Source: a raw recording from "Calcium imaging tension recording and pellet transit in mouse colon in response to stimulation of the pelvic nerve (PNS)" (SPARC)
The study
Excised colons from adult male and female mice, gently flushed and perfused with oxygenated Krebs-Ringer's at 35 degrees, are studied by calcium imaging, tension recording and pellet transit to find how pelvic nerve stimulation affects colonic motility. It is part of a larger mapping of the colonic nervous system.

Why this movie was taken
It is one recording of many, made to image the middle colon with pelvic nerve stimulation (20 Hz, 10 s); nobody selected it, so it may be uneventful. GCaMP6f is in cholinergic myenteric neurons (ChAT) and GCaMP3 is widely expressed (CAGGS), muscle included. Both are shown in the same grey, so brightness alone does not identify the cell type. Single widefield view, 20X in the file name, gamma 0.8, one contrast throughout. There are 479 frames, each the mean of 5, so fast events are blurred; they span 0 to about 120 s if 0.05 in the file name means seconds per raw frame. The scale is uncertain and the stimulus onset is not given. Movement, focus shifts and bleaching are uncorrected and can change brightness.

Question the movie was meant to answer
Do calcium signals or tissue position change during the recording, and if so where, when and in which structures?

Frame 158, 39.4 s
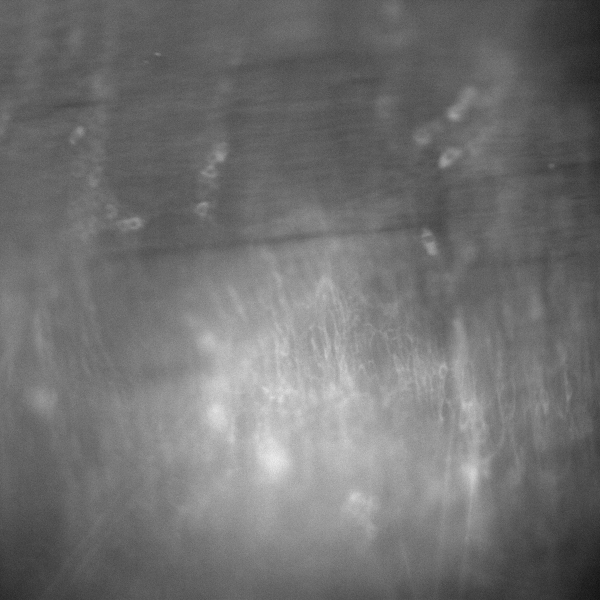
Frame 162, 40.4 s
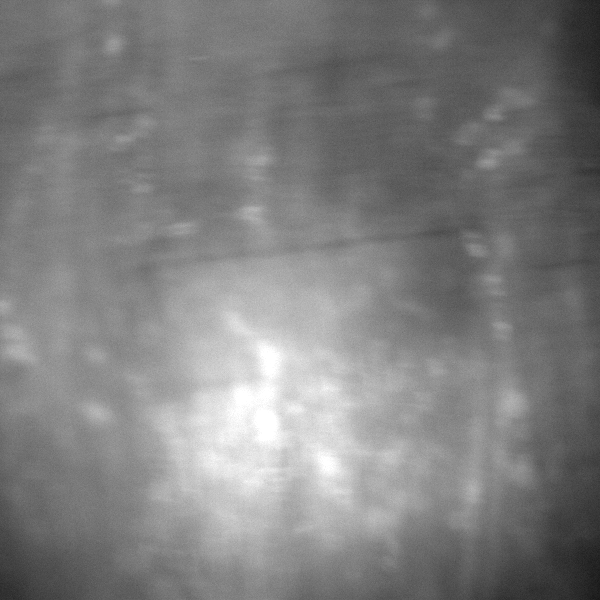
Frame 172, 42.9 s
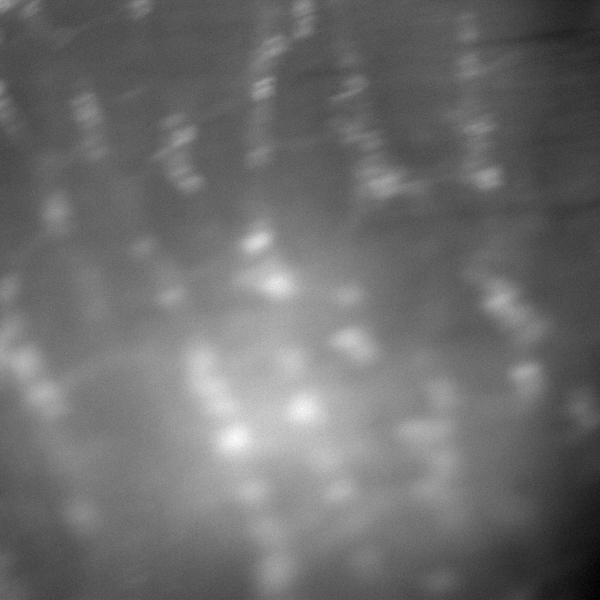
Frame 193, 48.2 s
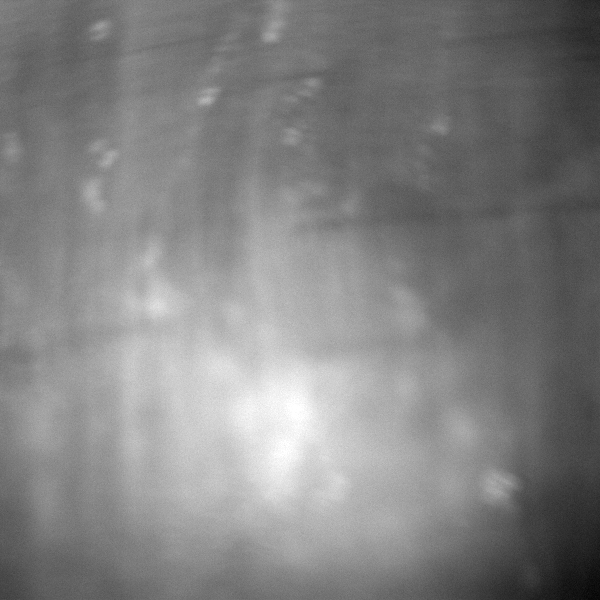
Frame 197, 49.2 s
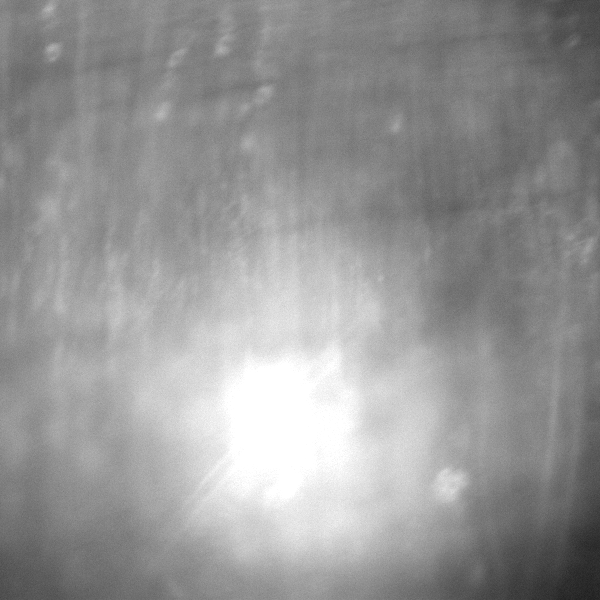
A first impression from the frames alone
Abrupt switch at about 40 s: motion reverses, muscle glow surges and neurons are recruited, possibly as the train ends. Frames: the patch holds in its leftward position from about 36 s. Within about 1 s of 39.9 s it starts to sweep rightward, the central glow saturates, and blurred cell bodies brighten. Neuronal brightness then peaks at 44.4-44.9 s. The stimulus is unmarked here, but the published protocol (PMC11937701) would end a 10-s train near 40 s. Inference: the event may have two phases, a pull during the train and a rebound excitation after it, as can follow inhibitory junction potentials in gut. The switch also falls on a regular slow muscle episode, so coincidence is a real alternative.

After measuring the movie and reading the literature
Nerve-evoked colon contraction reverses near 40 seconds
In one recording, about ten seconds after the probable start of nerve stimulation, a patch of mouse colon reversed direction while its glow and its nerve-cell clusters brightened, which fits an ordinary delayed contraction, although this movie cannot exclude a rebound when the stimulus stops.

What cannot be tested comes first. The train is unmarked, its length is not varied, and only one movie has a muscle reporter. The cause is therefore inferred.

The event is seen once in one movie. The tissue, pulled about 250 px left from about 33 s, starts back at 39.1-39.5 s in all 15 fitting windows and sweeps about 380 px right by 44.5 s. The central glow rises most steeply at 39.4 s, but its onset fit ranges from 37.4 to 41.0 s, so glow and reversal cannot be ordered. Ganglia brighten: upper-field contrast exceeds the maximum of 439 outside frames in 35 of 40 frames from 38 to 48 s, and 5 of 5 recognisable ganglion chains are brighter at 42.7 s. Averaging five frames would lower cell contrast, to 0.67 in a smear test, and could not make the sweep.

Several results go against a neat story. Spots chosen in the bright frame brightened in 43 of 46, but spots chosen earlier did so in only 25-30 of 46, and random points rose too. Tissue deformation spoils same-cell matching, so I claim ganglion brightening, not a same-cell ratio. Onset is 38.7 s by field contrast but 41.9 s in 18 of 20 followed spots. The 44.4 s peak coincides with a focus maximum. It is neither one switch nor a unique surge: one equally steep comes at 47.7 s, and flicker starts near 34.3 s.

The reader's rebound reading is possible but not favoured. The published protocol starts the train at 30 s, and the nNOS movie moves at 30.0-30.4 s. On that timing the reversal begins 0.5-0.9 s before the train ends, a margin that a start error of about 1 s would remove. The nNOS movie shows no matching switch, but it is a different preparation without muscle signal.

The better explanation is an ordinary evoked contraction. PMC11937701, the nearest paper opened, reports a distal pre-contraction 2.5 +/- 0.9 s after pelvic stimulation, two-step movement with muscle and neuronal calcium in spontaneous contractions, and the same neuronal substrate after pelvic stimulation. Distal field stimulation moved the middle colon at 6.7 +/- 2.3 s. Its early neuronal response within 1 s was not detected here, masked by a muscle episode. Assigning phases to distal and local muscle is inference.

Slow muscle episodes predict 40.3-40.6 s, so coincidence may set the moment but not the size.

A 10 s train and a 9-10 s latency cannot be separated in one movie. Varying train length would. What remains new is only this combined-reporter example; interest is low.

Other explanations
1. Rebound at train end. FOR: reversal is 0.5 s from nominal offset; most ganglion brightening follows 40 s; post-stimulus contraction has been proposed (Koh 2022, citation only, not opened). AGAINST: reversal is at 39.1-39.5 s in all 15 windows and ganglion contrast exceeds all outside frames from 38.7 s, both before nominal offset, but a start about 1 s early would remove this, and glow onset is too loosely fitted to help. An equally steep glow rise at 47.7 s has no nominal train edge; flicker begins at 34.3 s; the 1 other movie has no matching switch. PMC11937701 reports that NO-synthesis block did not reduce contractions, though nitrergic silencing reduced propagation in 6 of 8 samples, which partly favours a nitrergic role. Likelihood about 0.13.
2. Coincidence with slow muscle episodes. FOR: spacing before (5.4 s) predicts 40.6 s and after (5.0 s) 40.3 s; observed 39.7 s. AGAINST as whole cause: displacement and ganglion contrast exceed every other episode. It may set the timing. About 0.12.
3. Focus, movement or display artefact. FOR: 44.4 s is a focus maximum; random points also rise; spot ratios depend on which frame spots are chosen in. AGAINST: at 42.7 s, blurred, upper-field contrast is 22.3 against a maximum of 11.2 in 120 earlier frames, several of them sharper; 5 of 5 chains brighter. About 0.05 for the whole event.

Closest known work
Nearest, opened in parts: PMC11937701. Same: 20 Hz 10 s PNS at 30 s, mouse middle colon, evoked contraction, two-step movement, muscle calcium (CAGGS-GCaMP3) and cholinergic recruitment (ChAT-GCaMP6f). Differs: the two reporters are described in separate mice, and the passages read have no PNS train-offset test. Left as new: only this combined-reporter example and the untested offset question.
Koh et al 2022 PNAS: known here only as a citation in PMC11937701; two searches did not return it; not opened. By title, inhibition-driven post-stimulus responses in ICC, closest to the rebound reading.
PMC4639702 (passages opened): mouse colon neurons with motion tracking; in one example a neuronal cluster about 10 s after contraction onset, and contraction about 5 s after the end of oral elongation. Different stimulus.
PMC8355373 (passage opened): coordinated neuronal bursts and matching junction potentials; abstract reports about 2 Hz coherence. No PNS in what was read.
PMC7418536 (abstract only): about 2 Hz myenteric firing. PMC6416298 (abstract only): nitrergic tonic inhibition of ICC calcium.

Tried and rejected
First registration script failed on a library argument; replaced by Fourier correlation. Early cholinergic response as a time stamp: masked by a muscle/focus episode peaking at 29.9 s, no known positive tested, so not evidence of absence. nNOS onset hinges too loose (28.4 s, 27.7-29.9; 30.4 s, 29.6-33.6); the 30.0-30.4 s estimate comes from velocity and cell traces that include motion. Selection control for matched spots came out weak when spots were chosen early, so the earlier threefold same-spot claim is withdrawn and replaced by the selection-free measure. Local tile matching recovered upper-field tiles only partly (correlation 0.41-0.72 for three tiles, 0.07-0.21 for the right-hand one). Glow-before-reversal order is withdrawn because glow onset varies by about 3 s with window. Flicker as 2 Hz neural drive: sampling limit is 2 Hz and spectral peaks include 1.47 and 0.91 Hz, so frequency and origin, lamp included, stay unsettled. Search for rebound papers did not return Koh 2022.

